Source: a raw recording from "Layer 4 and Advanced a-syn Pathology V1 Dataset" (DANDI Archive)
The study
Alpha-synuclein preformed fibrils, which seed Lewy-like aggregates, were injected into mouse primary visual cortex (V1), and neuronal calcium was imaged there in vivo: layer 4 at 3-6 months after injection, and other mice at an advanced stage.

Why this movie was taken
It is one of many runs collected to follow V1 activity. This is a spontaneous activity run, not a visual stimulation run, in live Scnn1a-Cre:GCaMP8s mouse 1459, 4 months after injection; the file does not say whether it received fibrils or was a control. Two-photon imaging of GCaMP8s, targeted mainly to layer 4 excitatory neurons; it brightens when they fire and does not label aggregates. Left: fluorescence, fixed contrast. Right: same field, dF/F against each pixel's 30th percentile in this clip, black 0% to white +87%; fine speckle is noise and embossed edges are tissue motion. So steadily bright cells can look dark on the right. Raw rate 10 Hz, 4 frames averaged (0.4 s per movie frame); 150 frames, 0-59.6 s, an excerpt (raw frames 1579-2178 of 3000). Frames rigidly aligned and smoothed; bleaching not corrected. Scale not recorded; view may be rotated or mirrored. The excerpt was not chosen for its content and may be uneventful.

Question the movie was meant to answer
Which cells, if any, change in brightness without a set visual stimulus, when, how often, and singly or together?

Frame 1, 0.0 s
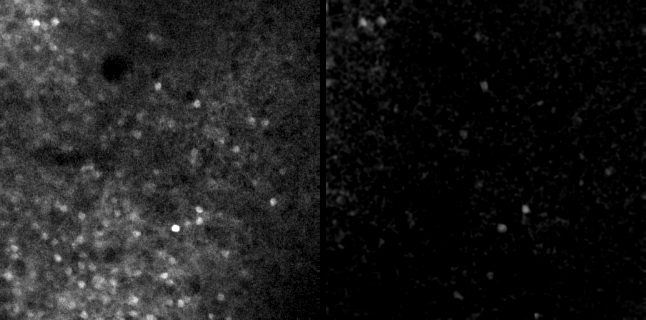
Layer 4 excitatory neurons of mouse primary visual cortex, the main target of thalamic visual input, fill this field. They normally pass that input to local partners and upper layers, and without a set stimulus they still fire through ongoing thalamic drive, recurrent excitation and shifts in arousal, restrained by unlabelled interneurons. Each action potential lets calcium into the soma; GCaMP8s binds it and brightens quickly, then dims over hundreds of milliseconds or longer as calcium is cleared, so these 0.4 s averages report bursts better than single spikes. The run asks which cells fire spontaneously, and whether alone or together; whether this mouse received fibrils is unknown.

The network is mostly quiet now. Many small round somata stand out from a haze of out-of-focus cells and neuropil, yet few rise above their own baseline. The brightest soma and a nearby neighbour are moderately elevated, as are a distant pair and a few fainter cells, so these neurons probably fired just before or during this frame. Most other bright somata show little dF/F, so their brightness probably reflects high expression or sustained calcium rather than a new transient. One frame cannot establish coordination. The unlabelled round and elongated gaps are probably blood vessels.

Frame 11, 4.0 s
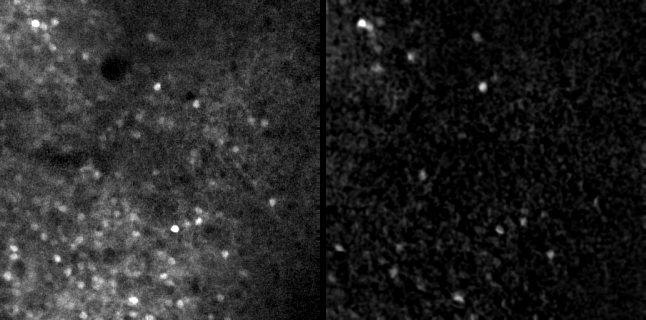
The network is becoming more active cell by cell, not in one shared burst. Two separated neurons jump between 0.8 and 1.2 s: one beside the small vessel gap is nearly back to its baseline by 2.0 s, consistent with a brief burst, while the other, near the sparsely labelled edge, stays bright through 2.0 s and fades more slowly, probably after more spikes.

Other cells build up instead. The brighter member of the distant pair and a neuron between the large and small vessel gaps climb over about 3 s, while the pair's other member fades, so neighbours do not simply share one signal. Such ramps suggest repeated firing that adds calcium faster than the cell clears it. By 2.8 s a neuron by the large vessel and another in the densely labelled region have joined and stay elevated. This overlap could reflect a shared rise in arousal or thalamic drive, but the staggered onsets fit largely independent firing too, and most somata remain quiet.

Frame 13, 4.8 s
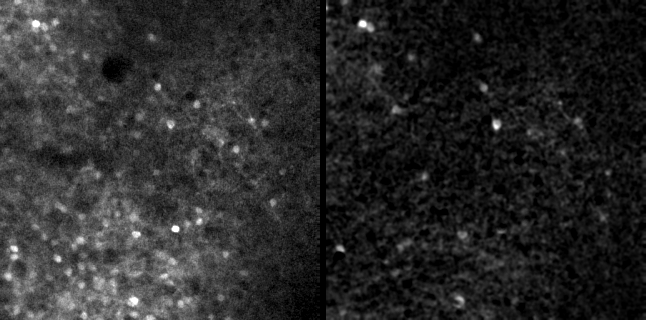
Firing passes to a different set of neurons while several earlier responders recover. The cell between the two vessel gaps stays bright through 4.4 s, then drops by 4.8 s, and the neuron beside the large vessel fades steadily, as expected when spiking slows and calcium is cleared. The brighter member of the distant pair stays near the top of the dF/F range while its original partner remains dim. A third soma touching the bright cell has risen with it since about 1.6 s, is strongest at 4.4 s and then dims; shared input or spill-over from its brighter neighbour could explain that overlap.

At 4.8 s a soma just beyond the small vessel gap brightens sharply within one frame, probably from a burst. Several weaker rises appear with it, including a soma with a thin process, probably a dendrite, and patches of surrounding neuropil. This is the nearest thing yet to a shared event, perhaps from common thalamic or arousal-related input. However, the vessel gap shifts and somata gain one-sided edges in the same frame, so brain movement, possibly bringing new structures into focus, could explain some of the weaker rises.

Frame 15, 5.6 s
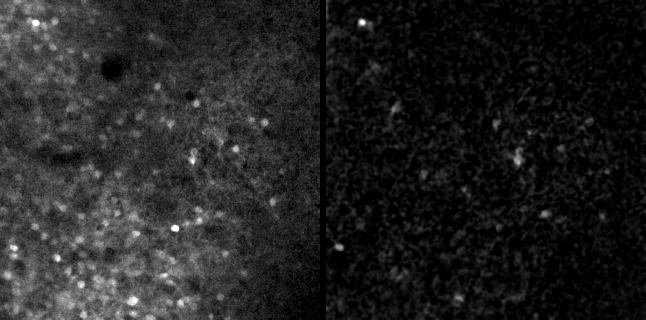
The apparent shared event at 4.8 s does not spread. The soma just beyond the small vessel gap falls to roughly half its rise by 5.2 s and is faint by 5.6 s, as expected after a short burst when calcium is cleared. The soma with the thin process and the surrounding neuropil also fade, so any common input was brief, although tissue movement may account for part of these changes.

Firing instead appears in other cells. Deeper in the same neighbourhood, a neuron barely visible at 5.2 s is strongly bright at 5.6 s, with a ring-shaped neighbour touching it. The ring is probably a second soma whose nucleus excludes the indicator; these two may share input, or one cell's signal may spill over. Another soma, farther toward the densely labelled region, rises in the same frame. The vessel gaps are still shifting, so a focus change could contribute. The brighter member of the distant pair stays high as its partner fades, and most somata remain quiet: activity is sparse and changes hands.

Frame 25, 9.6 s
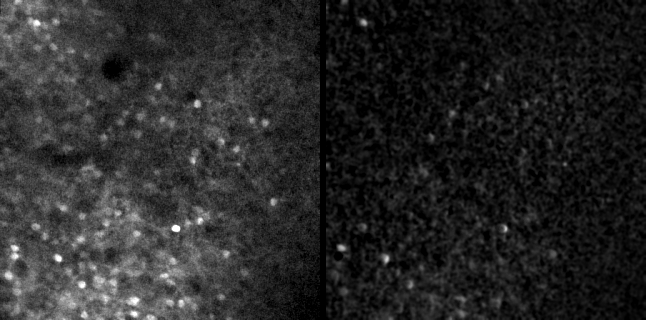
Activity thins out again as the burst ends, leaving isolated neurons. The touching pair stays bright through 6.4 s and is faint from 6.8 to 7.6 s; its brighter member flashes once more at 8.0 s and is nearly gone by 8.4 s, probably a short second burst. The soma just beyond the small vessel gap also brightens again at 7.2 s after its burst at 4.8 s.

The steadiest responder is a soma at the outer edge of the dense region. It has been clearly raised since about 3 s and holds near +40 to 50% throughout, so it is probably firing repeatedly. A soma near the end of the elongated vessel gap rises at 6.4 s and again at 8.0-8.4 s. The neuron between the large and small vessel gaps, quiet since its earlier ramp, returns at 8.0-8.8 s and is faint by 9.6 s. These later rises overlap, but without a wider event shared input is only a guess. The brighter member of the distant pair falls to about +22% by 8.0 s, then partly recovers.

The brightest soma shows a crescent that switches sides, which points to tissue movement, so its elevation at 0.0 s may not have been firing. The one-sided rise of another bright soma at 9.6 s, as the small vessel gap blurs, needs the same caution.

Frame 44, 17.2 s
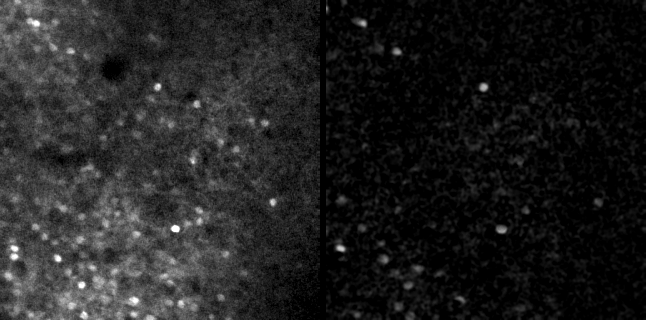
Several neurons now hold activity for seconds, with overlapping but staggered onsets. GCaMP8s would dim within a second or two after a single burst, so they probably keep firing. The outer-edge soma of the dense region stays active throughout and is strongest around 11.6-12.8 s. A different dense-region cell leads at 11.2-12.8 s. The brighter member of the distant pair has a second long bout from about 10.8 to 13.6 s, and a soma touching it on the far side peaks at 14.0 s as it fades.

The brightest soma fills evenly by 12.0 s, peaks at 12.4-12.8 s, stays high to 16.4 s and eases by 17.2 s. Tissue movement alone would not explain this, so my caution about this cell should not exclude real firing. The other soma questioned at 9.6 s likewise strengthens as a whole cell, peaking at 14.8-16.0 s alongside a neighbour that rises then and fades with it. A soma near the sparse edge joins only at 15.2-16.4 s.

The repeat responder between the vessel gaps fires again from 16.4 s, and a neuron beside the large vessel from 16.8 s, as the others decline. Shared excitation or arousal might favour these overlaps, but most somata and the neuropil stay near baseline, arguing against a network-wide event.

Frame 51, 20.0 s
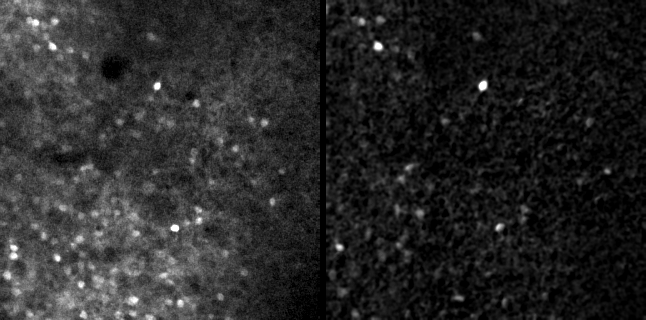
The strongest firing now concentrates in two neurons while much of the earlier group quiets. The repeat responder between the two vessel gaps climbs further and stays near the top of the dF/F range from 18.0 to 20.0 s. This is its strongest response so far, and with no decay it is probably still spiking. Near the large vessel, the neuron active at 17.2 s fades as a close neighbour rises from 17.6 s, dips at 18.4 s, then climbs higher by 19.2 s, suggesting two bouts of firing. The two strong responders overlap, but that dip is not clearly matched in the other, so shared drive is only possible.

The cell near the sparse edge returns to baseline, but not every earlier cell stops. The brightest soma refills evenly at 18.4 s and is still moderately raised at 20.0 s, the outer-edge soma holds near +60%, and the distant pair's brighter member stays around +40%. Small somata near the end of the elongated vessel gap brighten weakly from 18.4 s as the surrounding haze lifts slightly. That may be mild common input to the neuropil, but a small focus shift could look similar.

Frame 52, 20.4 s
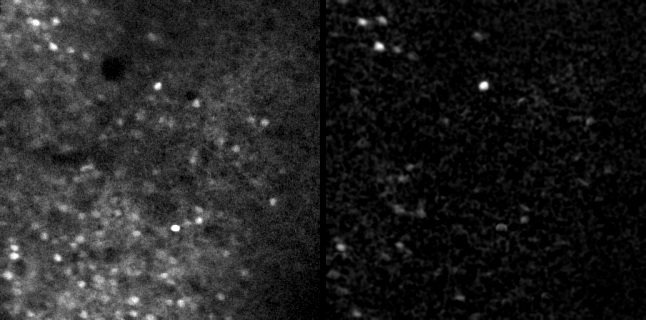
The two leading neurons begin to ease, and nothing new takes over. The repeat responder between the vessel gaps is still by far the most active cell, but slightly below its level at 20.0 s. The strong responder near the large vessel also dims a little while remaining well above baseline. A small drop over 0.4 s fits slowing spikes with calcium still being cleared, although one frame cannot separate that from flicker.

The weak rises near the elongated vessel gap fade along with the surrounding haze, so any common input there was brief. Tissue movement is a strong alternative: both round vessel gaps sharpen in this frame, and the brightest soma's signal shrinks abruptly from a filled spot to a faint one-sided cap, so its drop need not mean firing stopped. Faint signals appear beside the responder near the large vessel, but they are too weak to call recruitment.

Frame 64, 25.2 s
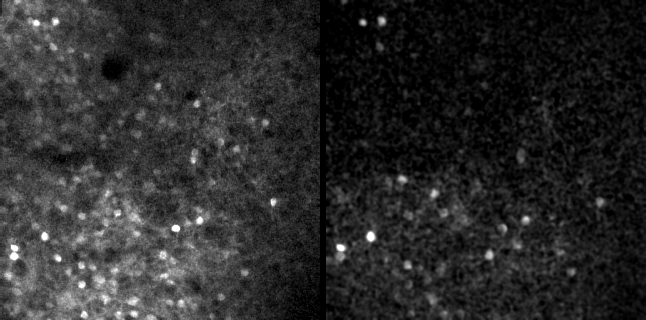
The two leading neurons fall silent, and activity moves first to the distant pair and then to the densely labelled region, where by 25.2 s several cells rise together. The repeat responder between the vessel gaps and the strong responder near the large vessel dip at 21.6 s, rebound together at 22.0 s and then fade over about 2 s, as expected when spiking slows and calcium is cleared. A soma beside the small vessel gap and a few others also flare at 22.0 s, so a brief shared input is possible.

Both members of the distant pair are now strongly active, the brighter one at 22.4-23.6 s and its partner peaking at 23.2-23.6 s. A soma near the elongated vessel gap, weakly raised since 18.4 s, peaks at 21.2-22.0 s but keeps about half its rise, so it probably fires on. The outer-edge soma, active for many seconds already, steps up at 22.4 s, and the cell touching it follows more weakly.

One dense-region neuron climbs from 24.4 s and is near the top of the dF/F range at 25.2 s. In that frame several scattered somata brighten and the neuropil around them lifts, while the neuropil toward the large vessel barely changes. With the tissue pattern steady and the small vessel gap still sharp, this is the best candidate yet for locally shared excitation, though a slight focus shift cannot be excluded.

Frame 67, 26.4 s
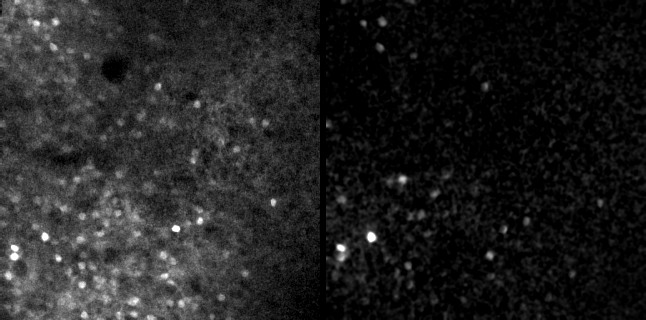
The locally shared rise breaks up within about a second, leaving a few neurons that keep firing on their own schedules. The surrounding neuropil and most of the weaker somata sink back toward baseline by 26.4 s, so any common excitation in the dense region was brief; part of that rise may still have been a focus shift.

The neuron that jumped at 25.2 s does not decay and is near the top of the dF/F range by 26.4 s, and one of the touching pair at the dense region's edge also stays high. Both are probably still spiking, because GCaMP8s should have dimmed after a single burst. Two others peak at different times: a soma near the brightest cell at 25.6 s, and one below the elongated vessel gap at 26.0 s, each then fading as calcium is presumably cleared. Such staggered peaks suggest that a shared input, if present, did not lock these cells together. The brightest soma keeps its one-sided crescent, so its signal remains doubtful.

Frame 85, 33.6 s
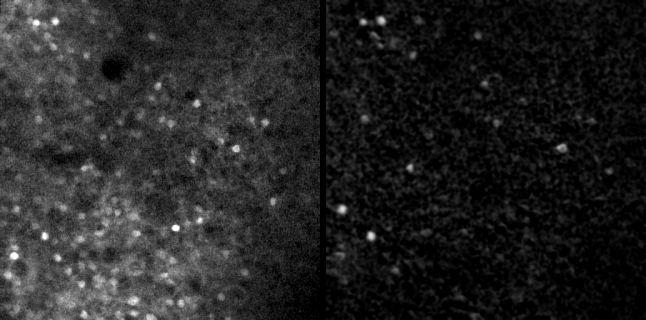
Sustained firing in the dense region winds down, and activity moves outward to scattered cells. The neuron that jumped at 25.2 s stays near the top of the dF/F range for over 7 s and weakens only slightly by 33.6 s. One burst would have decayed long before, so it probably kept spiking until near the end. The outer-edge member of the touching pair falls to about half its level by 28.4 s, partly returns around 30 s and is almost at baseline by 33.6 s, ending an active spell of nearly 30 s. Another dense-region soma peaks at 28.8 s.

Beyond the large vessel, four neurons overlap without matching. The strong responder of 20 s is active again at 27.6-28.8 s and then declines. The distant pair's partner builds up to the top of the range by 29.6-32.8 s, its brighter member returns at 30.4-33.2 s, and the neuron beside the large vessel joins at 30.8-32.4 s. Shared input could favour this local overlap, but it did not time their firing tightly.

Elsewhere responses are briefer: the brightest soma's neighbour peaks near 31 s, a cell in the sparse region at 32.4 s, and another there appears only at 33.6 s. A dense-region soma switches on at 31.6-32.0 s and stays bright. The neuropil stays near baseline, so no network-wide event is evident.

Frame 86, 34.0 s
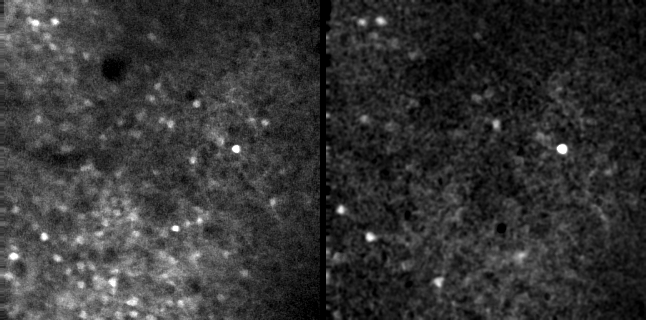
A widespread change arrives within 0.4 s, probably a mix of brain movement and real network excitation. The neuropil lifts above baseline across much of the field, most clearly in the dense region, and the field as a whole brightens by about a sixth, making this the broadest candidate for a shared event so far. The tissue also jumps sideways in the same frame, as it would if the animal moved. In other work, running strengthens excitatory responses in layers 2/3 and 4 during visual stimulation but affects fewer excitatory cells in darkness (PMC5030095), so a body movement need not have driven these neurons; behaviour is not shown here.

The clearest neuronal response is the sparse-region cell already rising at 33.6 s, which jumps to the top of the dF/F range as an evenly filled soma, probably a strong burst. A dense-region soma, a diffuse patch and the soma just beyond the small vessel gap also brighten.

The focal plane has probably shifted too: the brightest soma falls below its own baseline and the cell by the elongated vessel gap dims sharply, both abruptly, while thin processes appear elsewhere. Some new signals may therefore be structures entering focus. Several previously active neurons remain elevated, so not every cell changed.

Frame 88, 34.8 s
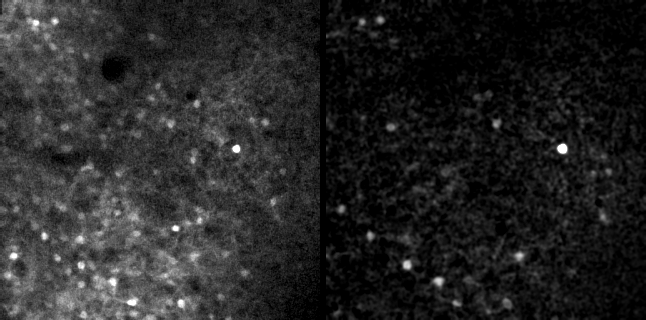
The shared rise ends within a second, but the active set does not return to what it was. The neuropil is still raised at 34.4 s and mostly back near baseline by 34.8 s. A brief wave of excitation could fade this fast, and the sideways jump has largely reversed. The focal plane has not clearly recovered, however: the brightest soma remains smaller and dimmer than before the movement, and the tissue pattern still matches the earlier one less well. Some of the change is therefore probably optical, though a movement-linked burst of input remains possible.

The sparse-region neuron stays at the top of the dF/F range throughout, so it probably did fire strongly; clipping hides any early decay. In the dense region, one active soma peaks at 34.4 s and stays bright, and the earlier diffuse patch resolves into a compact soma. Another soma there stands out only at 34.8 s, with fainter neighbours; these may have fired while out of focus. The neurons that were firing before the movement, including the long-active dense-region cell and the distant pair, decline together at 34.8 s. Reduced drive or a lasting focus change could both do this.

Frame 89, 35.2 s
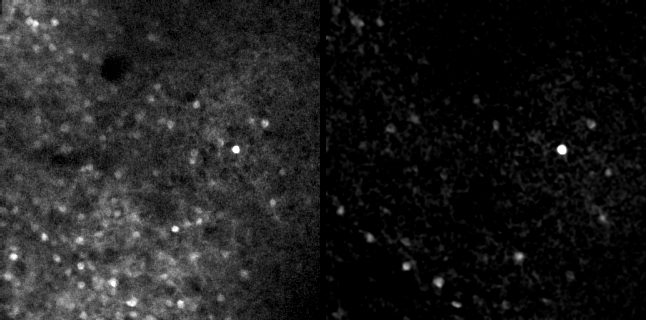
The changeover of active neurons is now nearly complete, but part of it is probably tissue displacement rather than neurons falling silent. The cells that fired before the movement, including the long-active dense-region neuron and the distant pair, are all down to less than half their level just before it. Dense-region somata that appeared during it also dim by modest amounts while the neuropil drops further. Calcium clearance after the event at 34.0 s would lower both, but so would a focus change: the small vessel gap blurs again, the distant pair loses its compact outline, and the brightest soma is still below its baseline.

The sparse-region neuron is the clear exception: it stays evenly filled at the top of the dF/F range, over a second after its jump. It is probably still spiking, although clipping could conceal the start of its decay. Three dense-region somata also remain well above baseline, so the fading is not uniform.

The neuron just beyond the small vessel gap weakens, and another soma farther toward the sparse edge rises modestly. That cell may have just fired, but a rise in a single frame during movement is weak evidence. No new shared event appears.

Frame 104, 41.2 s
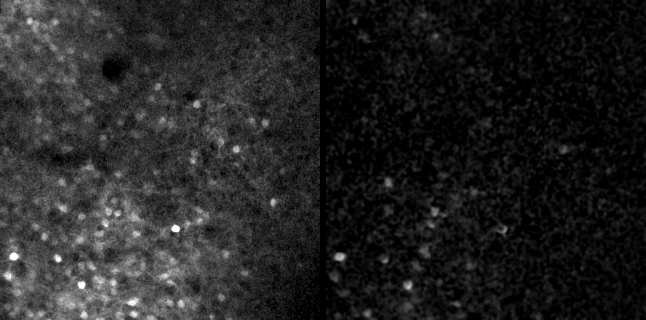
The burst around the 34.0 s event runs down, and firing passes to other dense-region neurons. The sparse-region neuron stays near the top of the dF/F range until about 37 s, then falls over the next 2 s to a faint signal by 39.2 s. More than 3 s of high signal supports repeated spiking, and the fall fits calcium clearance once spiking slows. Two dense-region somata instead peak around 37.2 s and fade through 40.0 s. The distant pair stays nearly silent; a different soma touching its brighter member flares at 37.6-38.4 s and is weak by 40.0 s.

By then the network is nearly quiet. The brightest soma regains its earlier size only around 41 s, so the focus change that began at 34.0 s probably lasted several seconds and may have hidden some firing. At the outer edge of the dense region, the once weaker member of the touching pair is active from 39.2 s and holds at 41.2 s, when another dense-region cell, climbing since 40.4 s, has joined it and a small cluster brightens weakly. That overlap could mean shared local excitation, but the brightest soma shows a one-sided rim, so tissue movement may explain the weaker rises. The staggered peaks still favour largely independent firing.

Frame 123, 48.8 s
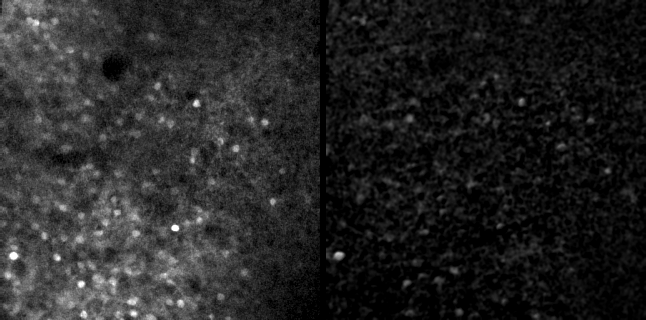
Two dense-region neurons carry most of this interval, and then the network falls nearly quiet. The cell that joined at 41.2 s reaches the top of the dF/F range by 42.4 s, stays there through 46.4 s, weakens by 47.6 s and is faint at 48.8 s. The outer-edge soma, active since 39.2 s, remains clearly raised even at 48.8 s. Both outlast a single GCaMP8s transient, so they probably spiked repeatedly; their different endings argue against one shared input controlling both.

The small cluster that was weak at 41.2 s strengthens at 42.4 s as nearby neuropil lifts, making brief local excitation more plausible. It dims at 43.6 s and partly returns at 44.8 s, but embossed edges at 43.6 s mean movement may explain that dip. Another dense-region soma jumps to the top of the range at 43.2 s, is still high at 43.6 s and fades over the next second, probably a short burst.

At 47.6 s, scattered cells, including those beside the large and small vessel gaps, brighten together with a slight neuropil rise, then weaken by 48.8 s. Shared drive or a focus shift could produce this.

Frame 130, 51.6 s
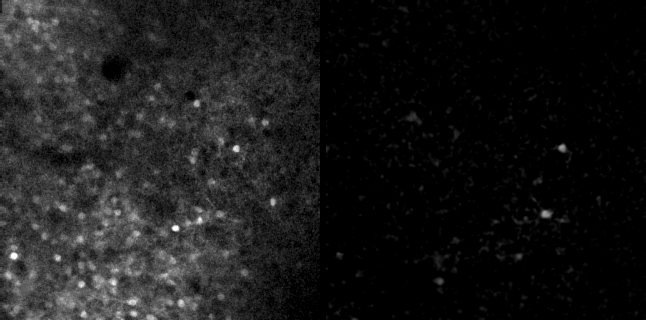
Activity passes from the dense region's outer-edge soma to a few cells with separate time courses. That soma, active since 39.2 s, stays raised until about 50.0 s, then fades quickly and is near baseline by 51.2 s, as expected when a long spell of spiking ends and calcium is cleared. The sparse-region neuron that fired strongly from 34.0 s returns for another bout: it builds from 49.2 s, peaks around 50.4 s and remains raised at 51.6 s, probably through repeated spikes.

At 50.0 s a dense-region soma, itself a responder of the 34.0 s event, brightens with a weaker one touching it as the neuropil lifts across the field. The pair dims over the next second while the haze falls. A brief shared input is possible, but the sparse-region neuron was already rising, so that input did not start its activity. The tissue is also displaced sideways from 49.2 to 50.4 s, as it was at 34.0 s, so movement may produce part of this lift.

At 51.6 s another soma, at the dense region's border beyond the brightest cell, stands out after only a hint at 51.2 s. It may have just fired, but the small vessel gap sharpens as the haze drops, so a focus shift could contribute.

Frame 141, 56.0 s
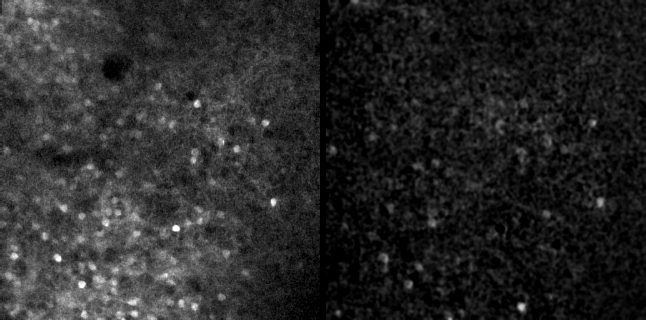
The two neurons leading at 51.6 s fall quiet, and the network passes through its quietest stretch so far, at about 52-53 s, before firing restarts in several cells at different times. Both are dimmer by 52.4 s and near baseline by 53.2 s, as expected when spiking slows and calcium is cleared. The border soma's signal was therefore brief, consistent with a short burst.

The neuron near the sparse edge that was active around 16 s, a different cell from the one active at 50.4 s, rises from 53.2 s, dips at 55.2 s and is strong again at 56.0 s, probably two bouts of firing. A soma at the dense region's far edge builds from 53.6 s and stays high. Briefer responders follow one another: a cell beyond the small vessel gap at 53.6 s, a neighbour of the earlier leader at 54.4 s, and another nearer the sparse edge at 55.2 s.

At 56.0 s two dense-region somata join as the haze lifts across the field, even where few cells are labelled. Shared excitation is possible, but the brightest soma's embossed rim and the sudden dimming of another bright soma mean that movement may contribute.

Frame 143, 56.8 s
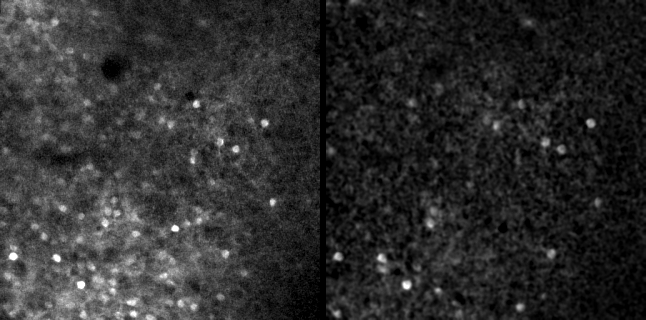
Many separated neurons are now active together, making this one of the clearest candidates for shared excitation in the run. It builds in steps. The dense region leads at 56.4 s, when the two somata that joined at 56.0 s strengthen, a neighbour brightens against one of them and the neuropil lifts further. By 56.8 s one of the two is near the top of the dF/F range while the other has eased, the outer-edge soma active earlier in the run has filled in from a faint ring, and several neurons between the small vessel gap and the sparse edge stand out as compact, whole cells. The sparse-region neuron and the soma just beyond the small vessel gap, both active before, are among those raised. Common thalamic or arousal-related drive could recruit such scattered cells, although most somata still do not join.

The neuron near the sparse edge and the far-edge soma instead fade, as expected when their earlier firing slows and calcium is cleared, so not all cells follow one input. Unlike at 34.0 s, the tissue pattern is not visibly disrupted. The small vessel gap does look sharper at 56.8 s, so a slight focus shift may still contribute to some of the rises; the brightest soma was already below its baseline before this frame.

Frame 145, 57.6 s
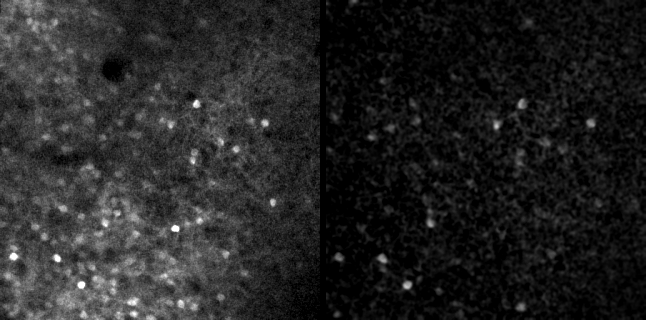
The broad rise at 56.8 s comes apart within 0.8 s, and its members do not switch off together. The neuropil falls steeply across the field and a soma touching one dense-region responder fades, while the main dense-region somata dim only partly. This is consistent with a brief shared input on top of longer, cell-specific firing. Of the neurons between the small vessel gap and the sparse edge, two neighbours decline overall, whereas the one nearest the edge is strongest at 57.2 s and then eases. The far-edge soma has dropped from its earlier peak but holds near +30%, so it is probably still firing at a lower rate.

The soma beside the small vessel gap instead climbs steadily and is among the clearest responders by 57.6 s, probably from new spikes. A few weak rises also appear between the large and elongated vessel gaps. However, the small vessel gap blurs as the haze drops, so a focal shift may produce some weak rises and exaggerate the general fading.

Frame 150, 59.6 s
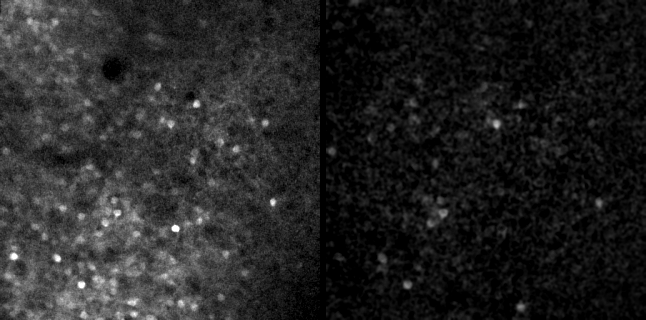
The broad rise at 56.8 s finishes dissolving, and a few neurons fire briefly at different times. The soma beside the small vessel gap stays bright through 58.4 s, then drops sharply by 58.8 s. A cell farther toward the sparse edge peaks again at 58.4 s and fades, while another between the large and elongated vessel gaps peaks at 59.2 s and weakens, both consistent with short bursts. The neuron near the sparse edge rises modestly at 59.2 s. The main dense-region responders dim overall.

The soma just beyond the small vessel gap, which also burst at 4.8 s, fades by 58.8 s, then returns and is the strongest responder at 59.6 s, probably through a second bout of spikes. A dense-region cluster also re-brightens then, but the neuropil lifts and the small vessel gap sharpens, so a focal shift may contribute.

Across this excerpt, spontaneous activity is sparse and recurrent, with staggered, seconds-long responses. Brief shared rises are plausible, best supported at 25.2 and 56.8 s, when the tissue stayed comparatively steady, and most confounded by movement at 34.0 s. Nothing here identifies an alpha-synuclein effect.

